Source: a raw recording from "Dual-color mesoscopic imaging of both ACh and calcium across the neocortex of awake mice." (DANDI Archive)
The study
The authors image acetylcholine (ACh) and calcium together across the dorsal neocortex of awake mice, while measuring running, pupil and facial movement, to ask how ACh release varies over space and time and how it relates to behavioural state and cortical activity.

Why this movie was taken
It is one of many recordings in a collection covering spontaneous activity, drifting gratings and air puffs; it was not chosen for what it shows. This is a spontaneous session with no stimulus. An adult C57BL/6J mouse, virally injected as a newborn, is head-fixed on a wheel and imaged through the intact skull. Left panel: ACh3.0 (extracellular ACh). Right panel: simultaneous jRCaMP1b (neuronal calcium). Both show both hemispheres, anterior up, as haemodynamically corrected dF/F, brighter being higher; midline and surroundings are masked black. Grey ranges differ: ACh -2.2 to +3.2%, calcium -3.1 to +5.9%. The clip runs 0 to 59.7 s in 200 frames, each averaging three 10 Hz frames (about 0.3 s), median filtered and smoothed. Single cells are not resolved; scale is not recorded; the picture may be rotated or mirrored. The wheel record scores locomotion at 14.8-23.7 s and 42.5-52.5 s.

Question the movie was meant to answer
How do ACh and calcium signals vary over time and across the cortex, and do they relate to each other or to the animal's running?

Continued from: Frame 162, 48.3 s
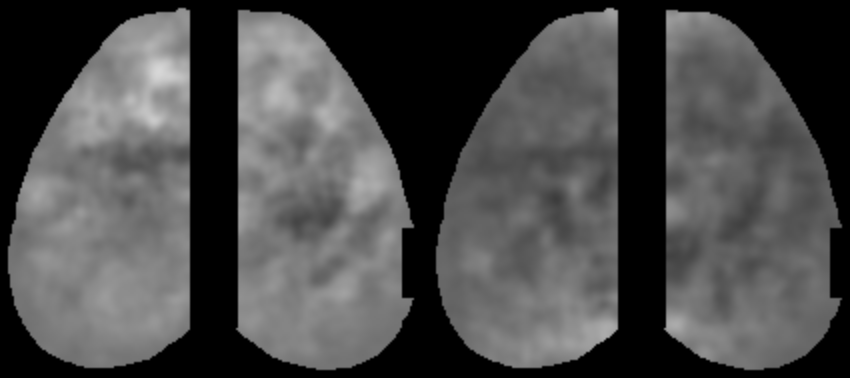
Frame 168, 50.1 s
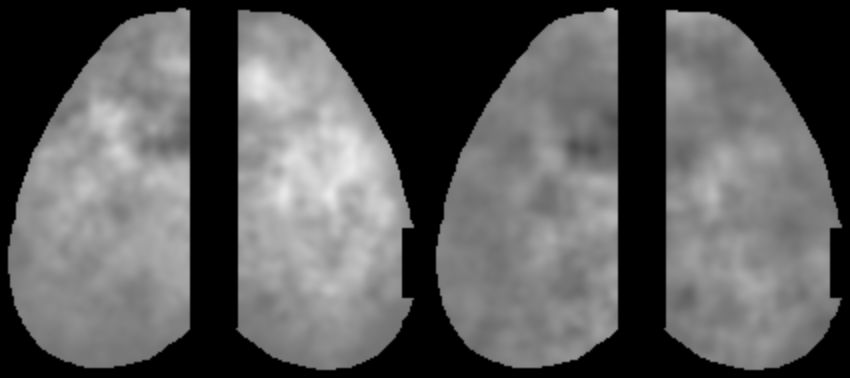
Cholinergic tone returns to central cortex while the mouse is still running, more strongly in one hemisphere, and neuronal activity recovers only modestly. Central ACh lows persist through 48.9 s, then lift quickly in that hemisphere by 49.2 s; by 50.1 s ACh is high through its probable motor and somatosensory cortex. The other hemisphere loses its frontal peak for about a second and recovers less, so the forward bias is interrupted. Renewed cholinergic firing could raise ACh during a sustained run, but the one-sided step may also include blood signal clearing.

Cortical neurons regain patchy medial and parietal calcium by 49.5 s, and central calcium peaks at about 1-1.4% at 50.1 s, together with ACh, while the posteromedial edge weakens. The two rise together here, but calcium stays far below its onset level although central ACh is well over half of its own in one hemisphere.

In the less active hemisphere, the band shared by both sensors contracts to a compact medial low, deepest near 49.2 s, then fades. Its matching place and timing favour a vessel or motion over local silencing.

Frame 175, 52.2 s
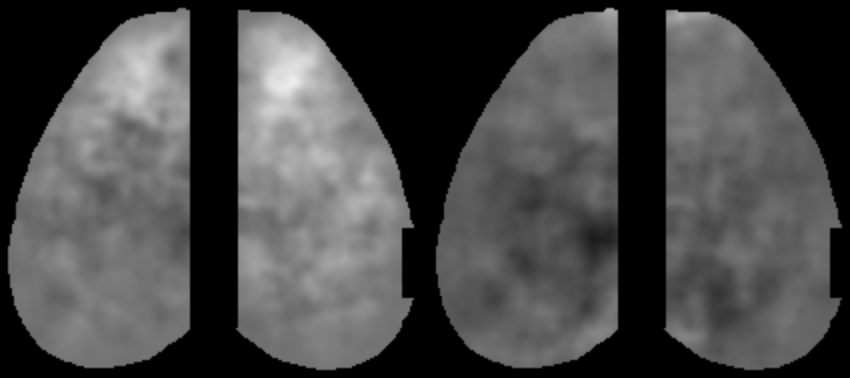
Cholinergic tone shifts forward again as the second run nears its scored end at 52.5 s, while posterior cortical neurons go quiet. ACh builds in frontal, probably motor, cortex of both hemispheres to about 1.4-1.8% by 51.0 s, holds to 51.6 s, and is still about 1% at 52.2 s. Central ACh fades meanwhile, further in the hemisphere that had recovered less. The first run ended with the same pairing of high frontal ACh and falling calcium, so frontal ACh is again raised for most of the run, perhaps reflecting a running or arousal state, or preparation to stop.

Calcium dips at 50.7 s, recovers across both hemispheres at 51.6 s, most in posterior, probably visual and retrosplenial, cortex, then falls widely between 51.9 and 52.2 s, most deeply in medial parietal and posterior areas. Slowing gait and waning visual flow could withdraw this drive before the scored stop, since wheel speed averages only 0.7 cm/s from 51 s to 54 s. A medial parietal low appears in both sensors at 51.9 s in one hemisphere, so blood signal or motion may exaggerate the quieting there.

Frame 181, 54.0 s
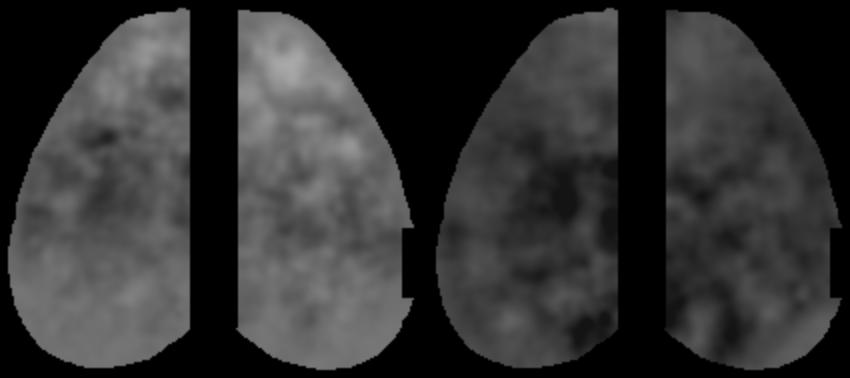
Cortical neurons quiet further in the 1.5 s after the scored stop, while cholinergic tone loses its forward bias and then weakens modestly. Calcium pauses near its reduced level until about 53.1 s, then falls progressively to 54.0 s across both hemispheres, deepest in central, medial parietal and posteromedial cortex, and now in frontal cortex too. This bilateral, stepwise decline strengthens the case that ending the run withdraws locomotor, limb and visual drive. The narrow, branching lows within it still suggest some vessel contribution.

Frontal ACh, probably in motor cortex, is still 0.7-1.0% at 52.5 s and fades to near zero by 53.1 s, leaving a more even pattern that is clearest at 52.8 s in one hemisphere. It partly returns there at 53.7 s. The first stop was also followed by frontal decline and broader ACh, so this may be a repeatable post-run shift. Posterior ACh is slightly raised at 53.4-53.7 s as calcium falls, so release is not simply tracking local firing. By 54.0 s central ACh is lower, especially in the other hemisphere. The small ACh lows at 53.1-53.4 s move too quickly to read as local release changes.

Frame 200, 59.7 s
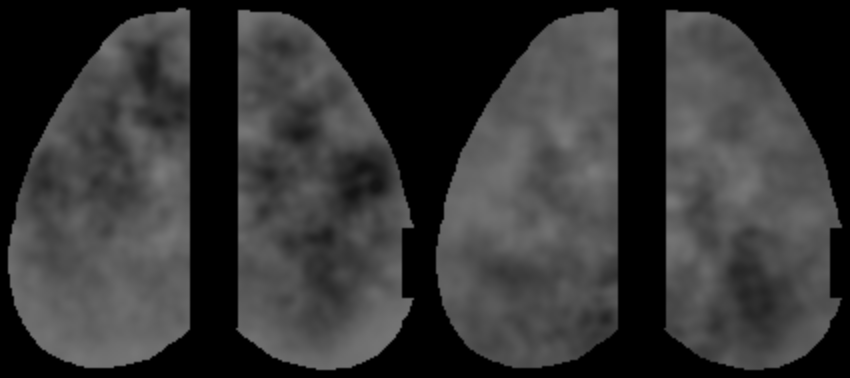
Cholinergic tone drains from the front half of the cortex over the seconds after the second run, while cortical neurons end up more active than at their low at 54.0 s. Frontal ACh, probably in motor cortex, is below zero by 54.9 s and near -1% in both hemispheres at 57.0-59.7 s, with central ACh as low and only a brief recovery at 58.2 s, whereas posterior ACh changes least. The first run was followed by a similar decline within about 6-8 s. Frontal ACh was already about -0.6 to -0.8% before each run, so most of this is a return to the resting level, which slower basal forebrain firing would produce at a pace ACh3.0 could follow.

Calcium recovers partly at 54.9 s, falls again posteriorly and centrally by 55.8 s, then returns toward baseline in frontal and central cortex by 59.7 s. Posterior, probably visual, cortex remains near -1.2% in both hemispheres, with its deepest patch in one. Low frontal and central ACh therefore does not prevent neuronal recovery there.

A deep lateral ACh low in the hemisphere with that patch, at the display floor by 55.5 s, shifts medially, weakens and partly returns without matching calcium, suggesting residual blood signal. Across two runs, both systems follow onset and stopping, but through different cortical maps.

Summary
Basal forebrain axons release ACh across the cortex, while thalamic and cortical inputs drive the neurons whose calcium jRCaMP1b averages. At rest both signals fluctuate: calcium rises posteriorly at 1.2 s, then anterolaterally at 2.4 s, and falls widely at 3.6 and 33.9 s. At both run onsets (14.7-15.6 and 42.3-43.2 s) ACh surges in central and lateral, probably motor and somatosensory, cortex, while calcium rises mainly in probable visual, retrosplenial and parietal cortex. Central ACh then falls sharply within about a second. Frontal ACh instead stays raised, averaging about +1% through most of both runs against -0.6 to -0.8% beforehand. Posterior calcium outlasts the central ACh peak, weakens, and is renewed around 20.4 and 47.7 s. As the wheel slows near both stops, calcium falls while frontal ACh is still high, and frontal ACh drops within about a second of stopping. It then drifts to its resting level or below, most deeply in one hemisphere at 31.5 s. A shared running or arousal state, with sensory feedback, probably links the two systems; residual blood signal or motion probably adds to the fastest and one-sided changes.

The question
Largely answered for this clip. Averaged over the cortex, the two signals rise and fall together (correlation 0.81), mostly because both follow running; the correlation is about 0.5 away from the runs. Their maps differ: ACh varies most in frontal, central and lateral cortex, calcium most in posterior and medial cortex, and the spatial match within a frame ranges from none at the first onset to strong at 24.0 s. Both begin rising together at onset within 0.3 s; at the second run calcium peaks 0.3-1.2 s after ACh. In three-second averages frontal ACh follows the pupil closely (0.86), although it was lowest at 31.5 s with the pupil still large. Both also change without running. Two runs, 0.3 s frames, display saturation and fine texture shared by both sensors prevent firm conclusions on order or cause.

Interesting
1. Posterior ACh changes least, even when posterior neurons are highly active (16.5, 44.7 s), yet its small changes follow local calcium closely in posteromedial cortex. It was also smallest in another recording of this mouse and in two other mice. Cholinergic release there may be weaker, or sensor expression lower, and blood signal or optical crosstalk could give the match. The pattern is clear, the cause uncertain. Mapping sensor expression, imaging cholinergic axons and stimulating them uniformly would separate these.

2. Frontal ACh behaves like a running state, on for most of each bout whether calcium is high or low. In visual cortex cholinergic axons also signal running as on or off (PMC11281783). Confidence is moderate from two runs. Aligning many bouts to ACh, pupil and facial movement, then silencing frontal cholinergic axons, would test it.

3. Central ACh drops soon after both onsets (15.6-16.2, 43.2-43.8 s) while posterior calcium persists. Release may be phasic, but the drop is faster than ACh3.0 is expected to unbind. An air puff without running gave a similar fall in about a second, so running is not required. In visual cortex the ACh3.0 response to running onset is about three times the blood-related signal (PMC12119086), so the rise is probably mostly real and the fall may mix both. An ACh-insensitive mutant sensor, an isosbestic reference channel and two-photon axon calcium imaging would test this.

